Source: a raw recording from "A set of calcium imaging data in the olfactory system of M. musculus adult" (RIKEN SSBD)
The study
In vivo two-photon GCaMP imaging at several stages of the adult mouse olfactory system, comparing activity during nasal airflow and during odors at several dilutions. Narrow strips were scanned at about 28 Hz to follow single sniff cycles.

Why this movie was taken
It is one trial of many. A living, tracheotomized mouse receives artificial sniffing (inferred, one cycle per 0.6 s) and benzaldehyde 1:100 (inferred from the label) for 12 s. GCaMP3 reports calcium in olfactory bulb mitral/tufted cells (dendrites in glomeruli, inferred). Both panels show the same 441 x 24 µm strip. Top: gray fluorescence, fixed contrast. Bottom: dF/F against the mean of 48-53 s; black no change, red +30%, yellow +80%, white +150% or more, blue -25%, cyan -50%. The 274 frames, 0.102 s apart, each average 3 scans and cover 48.0-75.8 s of an 81 s recording. Stimulus times are not recorded; onset near 55 s is inferred from sampled trials of the series, so offset would be near 67 s. There is no breathing trace, and no motion or bleaching correction; detector offset is not subtracted.

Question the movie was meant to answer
Does mitral/tufted cell calcium signal change around the odor period, and if so where along the strip, in which direction, and with what timing relative to odor and sniff cycles?

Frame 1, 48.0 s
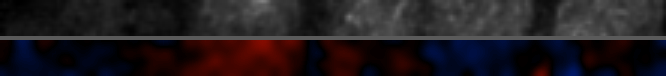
The strip crosses what are probably several olfactory bulb glomeruli. In each one, axons of sensory neurons sharing one odorant receptor release glutamate onto the apical dendritic tufts of mitral and tufted cells. Periglomerular and short-axon cells shape that exchange, mainly by inhibition. GCaMP3 reports calcium entering the mitral/tufted dendrites through voltage-gated channels and NMDA receptors, so it follows spiking and synaptic drive with a lag of tenths of a second. The tracheotomy separates breathing from nasal airflow, so the artificial sniff sets when air, and later benzaldehyde, reaches the epithelium. Airflow alone can drive some sensory neurons mechanically, so the odor must be read against an already rhythmic background.

The cells are now in the pre-odor state, about 7 s before the inferred onset. Five patches of labelled neuropil, roughly 55-80 µm across where both edges show, are of typical glomerular size; a narrower, dim strip of about 30 µm lies beside the left-end patch. The dark gaps between them are probably periglomerular cell bodies or vessels. One patch left of centre sits about 10% above its baseline mean across nearly its full width, while its neighbours are near theirs. This suggests tufts within one glomerulus fluctuating together, perhaps from sniff-driven or spontaneous input, though a single frame cannot exclude slow drift or tissue movement.

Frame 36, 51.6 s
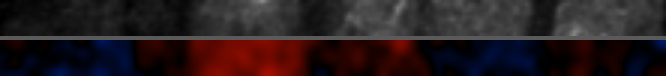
Mitral/tufted tufts in two neighbouring glomeruli are following the artificial sniff, before any odor is due. In the left-of-centre glomerulus, calcium rises to 11-16% above the mean and falls to 11-14% below it every 0.6 s, with six peaks between 48.5 and 51.6 s. Its right neighbour cycles by just as much but peaks about 0.1 s earlier. Each swing fills the glomerulus and stops at its edges, as expected if the tufts share one receptor's input. Landmarks hold still and the two glomeruli run at different phases, so drift or tissue movement cannot explain the rhythm.

The period matches the artificial sniff and no odor is present yet, so airflow itself probably drives these cells, through sensory neurons that respond to it mechanically; traces of odor in the air are an alternative. In other rodent work, sensory axons respond to airflow in about half of all glomeruli (PMC13116878). The small offset between the two glomeruli could come from different receptor-neuron latencies or local inhibition.

The left-end glomerulus shows only a ripple of about 4%, and the two at the right hardly follow the cycle, so airflow sensitivity differs sharply between glomeruli.

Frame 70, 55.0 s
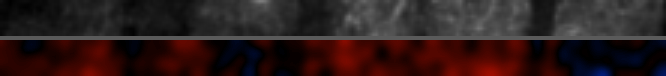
Airflow still paces the same two glomeruli, and only at the very end does benzaldehyde show a possible first effect. The left-of-centre tufts complete five more cycles, peaking at 13-16% above the mean and bottoming at 10-13% below it, with the last trough at 54.9 s. Their right neighbour cycles slightly ahead, with a weaker beat at 52.0 s. Neither glomerulus drifts up or down, so no odor effect is visible before 54.9 s and bleaching is negligible.

At 55.0 s the second-from-right glomerulus reaches about 10% above baseline, after staying within about 4% of it throughout. Its tufts scarcely followed airflow, so this small rise is more likely the leading edge of an odor response than another sniff fluctuation. The neighbour's simultaneous rise to 9% and the left-end rise to 6% lie within their usual range. The left-of-centre glomerulus is just leaving its trough and the rightmost is unchanged.

One rise of this size is not yet a secure odor response, but it comes at the phase when the airflow-sensitive glomeruli begin their next upswing, as expected if inhaled air is carrying something new.

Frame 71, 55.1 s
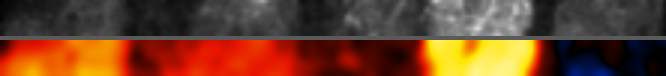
Mitral/tufted tufts in several glomeruli now fire into a strong, near-synchronous calcium rise, the first clear candidate odor response. Within about 0.1 s, the glomerulus second from the right jumps from about 10% to nearly 100% above baseline, filling its full width and stopping sharply at its edges. The left-end glomerulus goes from 6% to about 50%. The left-of-centre one reaches about 30%, twice its usual sniff peak. The glomerulus between the two responders, at 10%, is still within its ordinary airflow cycle, and the rightmost remains at baseline, so movement or a focus shift is unlikely.

This probably reflects benzaldehyde arriving with an inhalation: receptor neurons fire together, and shared glutamate drive plus dendritic coupling recruit sister tufts at once. The timing supports that, because the rise begins just when the left-of-centre tufts were due for their next airflow-driven upswing, 0.6 s after the last. Odor excitation there therefore rides on an existing sniff response.

The graded sizes would follow receptor affinity, with intraglomerular inhibition also scaling the output. The slight rise at 55.0 s in the strongest responder was probably its leading edge.

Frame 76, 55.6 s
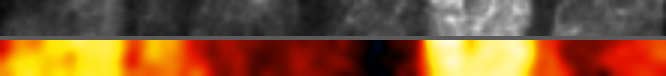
Within this one sniff, benzaldehyde's likely first volley separates into brief, prolonged and late mitral/tufted responses. Tufts in the glomerulus second from the right reach the display ceiling of 150% by 55.2 s and dip to about 115% by 55.6 s. The left-end tufts reach about 100% at 55.3-55.4 s and ease to 80%. These dips come about 0.6 s after the rise began, so they are probably the first sniff trough rather than a lasting decline. The left-of-centre tufts peak near 60% at 55.2 s and their right neighbour near 40% at 55.3 s, then fall to about 15-20% and 5%. The neighbour is thus a transient responder, not a non-responder as it seemed at 55.1 s.

The rightmost glomerulus rises only from about 55.3 s, to roughly 25% overall and 30-35% at its outer edge. The dim neuropil beside the left-end glomerulus begins rising at 55.1 s but lags at 30-40%, then steps to over 60% at 55.5 s, about 0.4 s after the strong onset.

Brief responses suggest input cut short by interneuron inhibition or receptor effects; prolonged ones suggest stronger receptor drive, though GCaMP3's slow decay contributes. Late ones may reflect lower-affinity receptors, later odor arrival or early inhibition. Such staggered timing argues against movement.

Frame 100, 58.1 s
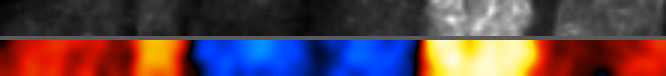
Benzaldehyde now drives lasting, opposite responses across the strip, renewed in the excited glomeruli with every sniff. The left-of-centre glomerulus and its right neighbour, both briefly excited at first, are below their pre-odor mean by 55.9 s and about 25% below it by 58.1 s, deeper than any airflow trough before the odor. The neighbour's sniff rhythm disappears and the left-of-centre one's shrinks to a ripple of a few percent, so these tufts are losing their airflow-driven activity. Periglomerular and short-axon cells could impose this; weaker receptor-neuron input, including odor antagonism of airflow-sensitive neurons, could do the same. Neighbouring borders hold still, so movement is unlikely.

The second-from-right tufts return to the display ceiling in each cycle and dip about every 0.6 s, from 55.6 to 58.1 s. The left-end tufts peak at 110% at 55.8 s, then cycle downward, with peaks falling to 60% and troughs to about 27%, probably through adaptation or growing inhibition. The narrow neuropil beside them also cycles every 0.6 s, but peaks exactly at their troughs, highest (about 90%) near 56.2 s. The rightmost glomerulus keeps rising, to about 40% at 56.7 s, and weakens after 57.3 s.

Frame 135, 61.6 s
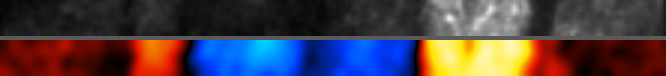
Benzaldehyde responses are settling into a maintained pattern of sniff-pulsed excitation, lasting suppression and fading weak responses. Every glomerulus that is excited still cycles at 0.6 s. The second-from-right tufts return to the display ceiling each time, while their troughs deepen from about 120% to 105%, so strong receptor drive continues and near-saturated peaks could hide some adaptation. The left-end peaks fall from about 50% to 40% and level off from about 60 s, with troughs down to 12-18%. The narrow neuropil's peaks, still at the left-end troughs, drop from about 60% to 45%. The rightmost glomerulus fades mainly at its outer edge, from nearly 30% to 10%. Receptor adaptation or accumulating interneuron inhibition could explain this.

The left-of-centre glomerulus sinks slightly further, from about 26% to 30% below baseline and to nearly 40% at its core, keeping a faint sniff ripple. Its right neighbour stays flat at about 25% below. Such unequal trends argue against bleaching alone.

Because suppression persists as weak excitation fades, it probably does not need those weaker responders. Inhibition recruited by the strong glomerulus, or reduced receptor input, could maintain it; in other mouse work, excitation and suppression across mitral/tufted glomeruli grow together with odor strength (PMC11908152, a preprint).

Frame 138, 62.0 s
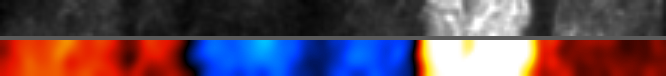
Mitral/tufted tufts receive a fresh sniff-timed volley of benzaldehyde input about 7 s into the odor, roughly the twelfth since onset. The left-end glomerulus begins rising at 61.7 s and climbs from 12% to nearly 40% above baseline by 61.8 s. The second-from-right glomerulus climbs with it from about 105% to near the display ceiling, and both hold there to 62.0 s. Receptor neurons therefore still fire in bursts, and the strong tufts' calcium had room to rise between them. At this stage the response is maintained, because each volley reaches nearly the same left-end peak as the few before it.

The narrow neuropil beside the left-end glomerulus falls from about 40% to 25% as its neighbour rises, which fits a different sniff phase; inhibition from that neighbour could contribute. The rightmost glomerulus dips to about 5% at 61.7 s and recovers to 15% afterward, about 0.1 s behind the strong responder, late as in the first response.

The left-of-centre glomerulus lifts by only about 3-4 points and its suppressed neighbour by 1 or none, suggesting that inhibition or reduced receptor input blocks most or all of their sniff-driven excitation.

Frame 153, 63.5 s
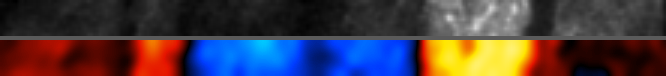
The odor-driven mitral/tufted tufts cycle with each artificial sniff, so benzaldehyde input is renewed rather than steady. Left-end calcium falls to about 14% above baseline at 62.3 s, 62.9 s and 63.5 s and reaches 40% at 62.5 and 63.1 s, one cycle per 0.6 s, with each peak and trough nearly the same. The second-from-right glomerulus cycles with it, between roughly 90-100% and near the display ceiling, perhaps because strong drive outlasts each inhalation and GCaMP3 decays slowly. There is no breathing trace, but the period matches the sniff and the rhythm the airflow-sensitive glomeruli showed before the odor.

The narrow neuropil peaks at the left-end troughs (62.3, 62.9, 63.5 s) and is weakest at 62.7 and 63.3 s, just after the strong responders peak. Equivalently, it peaks 0.35 s after them, matching its late second step at odor onset. The rightmost glomerulus peaks at 62.7 and 63.2 s, about 0.1 s after the strong responders. Different input latencies or inhibition probably set these phases.

The left-of-centre glomerulus stays about 30% below baseline with a ripple of a few points, and its right neighbour about 25% below with none, so their suppression is tonic.

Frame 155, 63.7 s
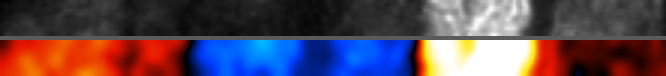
Another sniff-timed volley of benzaldehyde input reaches the two strongest glomeruli, the fourth since 61.6 s. Left-end tufts climb across the glomerulus's width from about 14% to 25% by 63.6 s and 40% by 63.7 s, while the second-from-right tufts go from roughly 90% to near the display ceiling. Its dendritic branches brighten in place, so movement is unlikely. The start, one 0.6 s cycle after the previous rise at 63.0 s, fits the sniff rhythm.

The left-end peak matches those at 61.9, 62.5 and 63.1 s but is only about 40% of the first volley's, suggesting that receptor adaptation or inhibition has reached a steady level rather than still growing.

The narrow neuropil slips from about 34% to 25% as its neighbour rises, again out of phase. The rightmost glomerulus moves only from 3-5% to 9% by 63.7 s, consistent with its slightly later timing. The left-of-centre glomerulus lifts by a barely visible 2 points and its suppressed neighbour not at all, so their inhibition, or loss of receptor input, still outlasts the sniff cycle.

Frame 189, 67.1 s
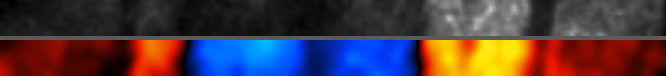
Benzaldehyde keeps driving one volley per sniff until about 66.7 s, when the expected next one fails to appear. The left-end tufts cycle between troughs of 16-20% and peaks that grow slightly, from 40% to 48%, so adaptation is no longer reducing their response. The second-from-right tufts cycle between about 93% and near the display ceiling. The peak at 66.7 s is the twentieth since onset, as expected for 12 s of odor at one sniff per 0.6 s.

By 67.1 s a new upswing should be starting, but the left-end tufts have fallen to 12% and the second-from-right tufts to 70%, below every earlier trough of the odor period. This is probably the first loss of odor near the inferred 67 s offset, though one weak sniff could look the same. The narrow neuropil rises to about 40% at 67.0 s, its highest in some 5 s, probably as its usual delayed response to the last volley.

The rightmost glomerulus cycles too, with peaks growing to about 30% at 66.2 s, now more on the side facing the strong glomerulus than at its outer edge. The left-of-centre tufts stay about 32% below baseline and their neighbour 25%, without visible recovery.

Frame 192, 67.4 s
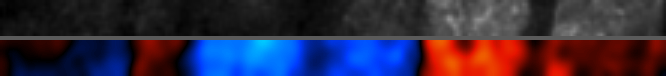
Benzaldehyde drive to the excited mitral/tufted tufts is probably ending, near the inferred 67 s offset. On the 0.6 s rhythm, a fresh volley should have been near its peak by 67.3 s. Instead, the second-from-right tufts fall steadily from 70% to about 33% above baseline. The narrow neuropil drops from about 37% to 10% with them, having given its delayed response to the last volley.

This smooth decline, halving in about 0.3 s, fits calcium clearance and slow GCaMP3 decay after receptor input stops; elsewhere GCaMP3 also returns slowly to baseline after single odor inhalations in these tufts (PMC4429559). The left-end glomerulus falls from 12% to just below baseline, with part of it about 7-10% below, perhaps because inhibition outlasts its excitation. The rightmost glomerulus holds at 16-18% and then slips to 10%, late as before. The left-of-centre tufts stay about 33% down and their neighbour 25%, so their suppression has not lifted as excitation fades. One missed volley could still be a weak sniff.

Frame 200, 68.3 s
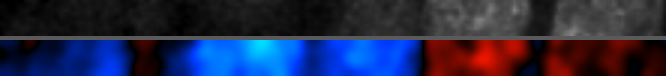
Strong benzaldehyde drive is gone, but the second-from-right glomerulus still receives a weak, sniff-timed volley. Its calcium falls from 33% above baseline to 22% by 67.7 s, rises to 38% at 68.0 s, then drops to 17% by 68.3 s. More than two sniff cycles have passed since the last strong peak without a return toward the display ceiling, so lost odor drive explains the decline better than the single weak sniff I had left open.

The rebound peaks where the second cycle after the last strong volley should, so it probably reflects lingering odor or airflow-driven input. The narrow neuropil rises to about 11% with it, although the two previously alternated. A slight focus shift is unlikely to produce this, because the left-end and suppressed glomeruli do not rise.

Left-end tufts sink to about 11% below baseline within a second of losing their excitation, too fast for bleaching and consistent with inhibition or reduced receptor input afterward. The rightmost glomerulus stays faintly raised at 5-10%. The left-of-centre tufts remain about 35% down and their neighbour 27% through the rebound, so their recovery, if coming, is slower than the loss of excitation.

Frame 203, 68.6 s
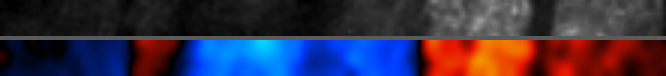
The second-from-right glomerulus probably receives another residual sniff-timed volley, so benzaldehyde drive has weakened without disappearing. Calcium in its mitral/tufted tufts bottoms out near 17% above baseline at 68.4 s, then climbs across the whole glomerulus to about 42% by 68.6 s, most on the side facing the rightmost glomerulus. The rise comes about one 0.6 s cycle after the small rebound at 68.0 s and about eight cycles after the volley near 63.6 s.

Odor lingering in the airway or mucus probably explains this better than airflow alone, since these tufts showed almost no sniff response before the odor. The narrow neuropil rises with them again, from baseline to about 10%, while the left-end tufts recover only slightly, to about 6% below baseline, as if the remaining odor no longer drives them effectively. The left-of-centre tufts stay about 35% down and their neighbour 26%. Their steadiness, with dendrites brightening in place, makes a focus shift less likely.

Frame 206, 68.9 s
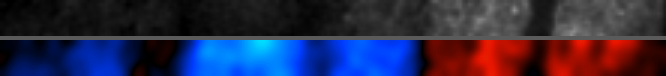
The residual benzaldehyde volley is over in the second-from-right glomerulus. Calcium in its mitral/tufted tufts falls from about 42% above baseline to 36% at 68.7 s and 20% by 68.9 s. Such a quick fall fits a brief burst of receptor input followed by calcium clearance and GCaMP3 decay. The side facing the suppressed glomeruli ends lower, near 15%, perhaps because different dendrites dominate there. The narrow neuropil falls with it, from about 10% to baseline, and the left-end tufts slip to about 11% below theirs.

The rightmost glomerulus does not share this fall. Its tufts hold near 14-17%, slightly higher on the side facing the strong responder, so whatever keeps them active is not following the same residual volley. Later or slower input, or less inhibition from the fading neighbour, could explain that. The contrast between these neighbours argues against a uniform focus shift.

The left-of-centre tufts stay about 35% down and their neighbour 26%, still without visible recovery.

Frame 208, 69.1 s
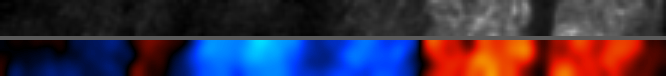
The second-from-right glomerulus receives a third residual sniff-timed volley. Calcium in its mitral/tufted tufts barely changes to 69.0 s, then jumps across the full width from about 20% to 40% above baseline at 69.1 s. With the rises near 67.9 and 68.5 s, this fits one volley per 0.6 s cycle, so lingering benzaldehyde probably still reaches its receptor neurons with each inhalation. The side facing the suppressed glomeruli doubles too, to about 30%.

The rightmost tufts climb smoothly instead, from about 17% to 28%, without waiting for the volley. They now lead with the part nearest the strong glomerulus, at about 33%, whereas the outer edge, strongest in the first odor response, is at only 18%. The two responses therefore probably involve different dendrites, perhaps even a second glomerulus at the edge. Weaker lateral inhibition from the fading strong glomerulus could release the inner tufts, though slow calcium buildup or an off-type response is possible.

The narrow neuropil rises to about 6% and the left-end tufts recover slightly, to 6% below baseline. The left-of-centre tufts stay about 35% down and their neighbour 27%, so this drive still does not lift them.

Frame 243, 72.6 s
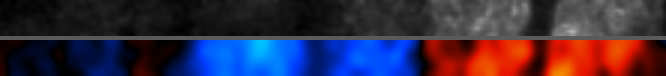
The second-from-right glomerulus keeps pulsing with each sniff, while the rightmost stays active without a sniff rhythm. In the former, mitral/tufted calcium swings between about 20% and 40-58% above baseline every 0.6 s, strongest at 71.0 s, with no steady fade. Lingering benzaldehyde probably still arrives with each inhalation, although after several seconds an airflow sensitivity raised by the odor is also possible. The narrow neuropil's pulses, about 10% until 69.8 s and in step with the strong glomerulus, die out by about 70.5 s. The left-end tufts ripple within about 8% of baseline, so their dip is largely over.

The rightmost tufts hold near 30%, drop to 13% at 71.7-71.8 s and return to 30% by 72.5 s. This slow change fits tonic drive or released inhibition better than repeated odor input.

The left-of-centre tufts stay about 34% down. Their neighbour begins to show small sniff-timed rises, from about 25% below baseline to about 20%, first visible near 70.5 s, so its airflow-driven input may be returning. Suppression that ignored the strong glomerulus's large decline weakens my 61.6 s idea that this glomerulus maintains it; lasting receptor desensitization or slow inhibition fits better.

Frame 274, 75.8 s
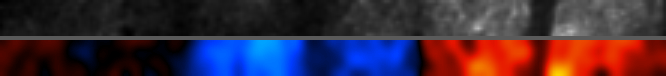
Airflow-paced activity returns to the suppressed glomeruli while the second-from-right glomerulus keeps its residual pulses. In the weaker of the two suppressed glomeruli, calcium now rises every 0.6 s to peaks that climb from about 19% below baseline to 8% below at 75.4 s, and falls back to about 20% below between them. The left-of-centre tufts lag behind, but from about 74.8 s they too cycle, from 31% below baseline up to 23%, peaking about 0.1 s after their neighbour, as they did before the odor. The recovery is thus a regrowing sniff response rather than a brief fluctuation, consistent with receptor neurons regaining airflow sensitivity or slow inhibition fading. Because one glomerulus leads, a single shared release is unlikely.

The second-from-right tufts still pulse each sniff, with peaks easing from about 44% to 33% and troughs from 19% to 12%, so the residual drive is slowly weakening.

The rightmost tufts stay about 25-33% above baseline almost 9 s past the inferred offset, near 40% on the inner side and above 60% at one small spot. They show little sniff rhythm, consistent with sustained after-activity rather than slow GCaMP3 decay alone. The left-end tufts are back near baseline with a ripple of about 4%, as before the odor.

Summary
In each olfactory bulb glomerulus, receptor neurons sharing one receptor type excite mitral/tufted tufts, while local interneurons limit that drive. GCaMP3 shows the resulting calcium with a lag. Before odor (48-55 s), the left-of-centre glomerulus and its right neighbour rose and fell by 10-16% every 0.6 s, probably driven by airflow. At 55.1 s, on the upswing of that rhythm, several glomeruli rose within about 0.1 s. The second-from-right tufts reached 150% above baseline by 55.2 s and the left-end tufts about 100% by 55.3 s. The two airflow-following glomeruli were excited only briefly, fell below baseline by 55.9 s and settled about 30-35% and 25% down, their rhythm nearly gone. The excited glomeruli received about twenty volleys, one per 0.6 s, until 66.7 s; the left-end ones shrank to a steady level by about 60 s. After the last volley excitation collapsed within a second. The second-from-right glomerulus kept smaller sniff-timed pulses to the end, probably from lingering benzaldehyde, and the left-end tufts dipped about 10% and recovered. The rightmost glomerulus stayed mostly about 30% raised from 69 s. From 70.5 s the neighbour's sniff rhythm regrew, followed from about 74.8 s by the left-of-centre one.

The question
Yes, within one odor condition. Mitral/tufted calcium changes in a glomerulus-specific way near the inferred odor period: up strongly second from right and at the left end (55.1 s), up more weakly and about 0.2 s later at the right, and briefly up then down left of centre and in its neighbour (from 55.9 s). Opposite changes with sharp borders and only about 1-2 µm of slow drift argue against bleaching or movement. Excitation ends after 66.7 s, when the next volley fails to appear; suppression outlasts it by several seconds. Timing follows the sniff: the rhythm has a 0.60 s period throughout, and in this and three other trials of the field, odor onset falls at the same phase of the pre-odor rhythm to within about 0.02 s. The main pattern repeats in those trials, although the neighbour responds weakly in one. Without a breathing trace, stimulus times or a blank trial, absolute latency and odor specificity remain open.

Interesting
1. The two glomeruli that follow airflow best before the odor are the ones benzaldehyde suppresses, and their recovery is a return of the sniff rhythm. Fairly sure of this, unsure of the cause: slow inhibition, receptor desensitization or odor antagonism of airflow-driven input. In another trial where the left-of-centre glomerulus kept more rhythm, its suppression was shallower, about 20%. Imaging receptor-neuron terminals in the same glomeruli, then blocking GABA receptors locally, would separate input loss from inhibition.

2. The rightmost glomerulus answers the odor first at its outer edge and with a sniff rhythm, but its after-activity lies on the inner side and is tonic. Other trials show the same shift, more weakly. Moderately sure. Different dendrites or a second glomerulus at the edge, plus an off response or release from inhibition, could explain it. Recorded valve times, varied odor durations and silencing of the strong glomerulus would test these.

3. The narrow neuropil beside the left-end glomerulus peaks 0.35-0.4 s after the strong responder during odor, near antiphase, but pulses in step with it afterward. This recurs in all four trials, so the switch is fairly sure; its cause is not. Odor strength may set the phase, through later-firing inputs or inhibition. Phase-averaging with a recorded airflow trace, at several dilutions and sniff rates, would test it.

